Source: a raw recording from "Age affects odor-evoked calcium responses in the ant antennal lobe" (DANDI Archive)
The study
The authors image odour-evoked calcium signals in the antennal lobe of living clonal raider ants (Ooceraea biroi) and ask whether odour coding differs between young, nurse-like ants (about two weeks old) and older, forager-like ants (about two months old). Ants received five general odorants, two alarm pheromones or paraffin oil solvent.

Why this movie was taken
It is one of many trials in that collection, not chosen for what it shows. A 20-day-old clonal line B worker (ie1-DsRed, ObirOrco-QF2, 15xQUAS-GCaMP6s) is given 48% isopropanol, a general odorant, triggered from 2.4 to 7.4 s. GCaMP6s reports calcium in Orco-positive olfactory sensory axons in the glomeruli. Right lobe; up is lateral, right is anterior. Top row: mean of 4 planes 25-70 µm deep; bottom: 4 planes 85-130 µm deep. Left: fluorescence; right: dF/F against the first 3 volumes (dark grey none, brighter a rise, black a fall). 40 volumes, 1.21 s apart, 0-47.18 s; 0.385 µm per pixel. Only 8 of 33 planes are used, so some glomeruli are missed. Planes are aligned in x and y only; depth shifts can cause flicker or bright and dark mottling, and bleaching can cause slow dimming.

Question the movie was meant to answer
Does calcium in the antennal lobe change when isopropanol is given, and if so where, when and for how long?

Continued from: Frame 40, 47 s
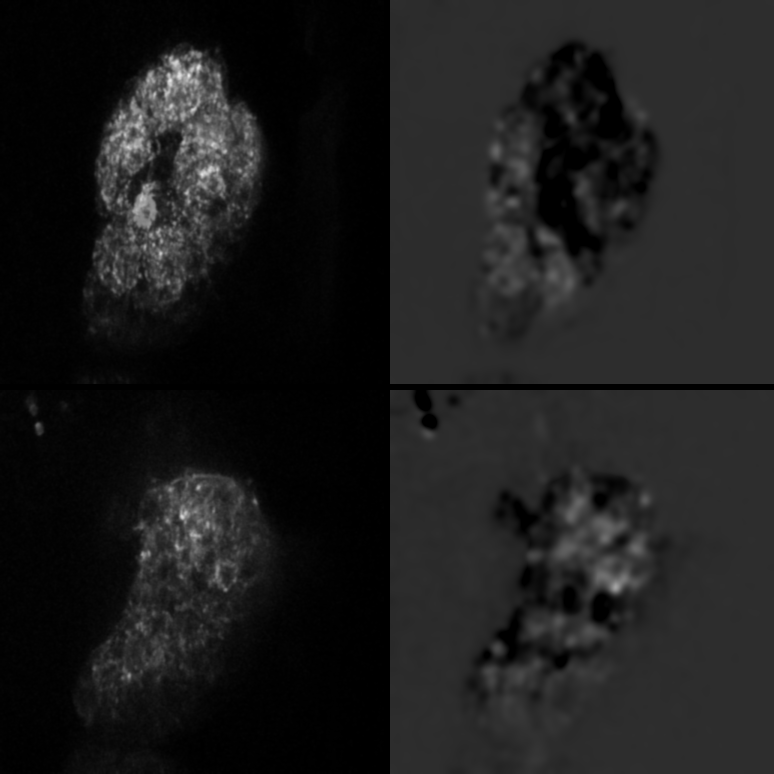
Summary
Orco-positive sensory neurons carry odour information from antenna to antennal lobe, where calcium enters their terminals during spiking and brightens GCaMP6s. Projection neurons and local neurons, unlabelled here, would read and reshape this input. The lobe was quiet until 2 s. At 5 s, during delivery, superficial lateral and anterior-edge terminals began to rise while the lobe also moved. From 6 to 8 s calcium probably rose across most of the deep lobe, strongest lateral-anteriorly, and in separate superficial groups. The typical deep rise peaked near three times baseline fluorescence at about 11 s; the superficial rise peaked at about 12 s, near 75% above baseline, so both outlasted the odour. By 19 s the superficial inputs had diverged: two medial clusters, a posterior-lateral patch and an anterior-edge patch stayed high while weaker areas faded. Lingering isopropanol or prolonged firing probably sustained them. The deep rise had halved by about 21 s, broke up by 30 s and neared baseline by 40 s, as calcium was presumably cleared. Depth shifts, clearest at 23-24 s, redrew superficial patches without changing the lobe-wide level much. At 47 s weak medial and patchy deep rises remained among widespread falls, which bleaching with some displacement explains better than inhibition.

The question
Yes for a response to the trial, with its exact map uncertain. dF/F is flat at 0 s, begins rising about 2-4 s after the trigger and is strong by 7-8 s. The deep response is broad, led by lateral-anterior glomeruli. The superficial one is more selective, clearest at 19 s in the medial, posterior-lateral and anterior-edge groups. Most of it lasts about 30-35 s, far beyond the 5 s delivery. Onset coincides with movement, but an abrupt shift changes the lobe-wide superficial signal by only a few per cent, and the deep signal returns to baseline while the bodies beside it stay dark. A second isopropanol trial in the same ant repeats the deep time course, peaking at about 12 s but about 60% as large, with a partly matching map; its superficial rise is much weaker. 3-Hexanone in this ant also drives a broad deep rise, larger and longer, so breadth is not specific to isopropanol. No solvent trial was compared, so air-flow or solvent effects and the number of responding glomeruli remain open.

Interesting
1. The posterior-lateral patch falls to half its peak only at about 30 s and the medial clusters at about 26 s, against about 23 s for the anterior edge. Their neurons may be more sensitive or adapt more slowly. Moderate confidence in the persistence, low in the cause, because displacement also reshapes these patches. A concentration series with a photoionisation detector tracking odour at the antenna would separate lingering odour from prolonged firing.

2. The bright oval glomerulus never rises: it dims slowly, by about 14% at the end, while its neighbours brighten. A bright oval in the same ant's second isopropanol trial is also flat. It may receive receptors insensitive to isopropanol, with dense axons or high resting calcium explaining its brightness. Moderate confidence in the lack of response, low in the cause. An odour panel imaged through its full depth, with a calcium-independent axon marker, would test this.

3. Deep glomeruli look rimmed at 0 s, evenly filled at 7 s and partly rimmed again at 47 s. Active terminals may extend into their centres, or different depths may have entered the planes. Low confidence. Dual-colour imaging with three-dimensional registration, plus axon staining, could decide.

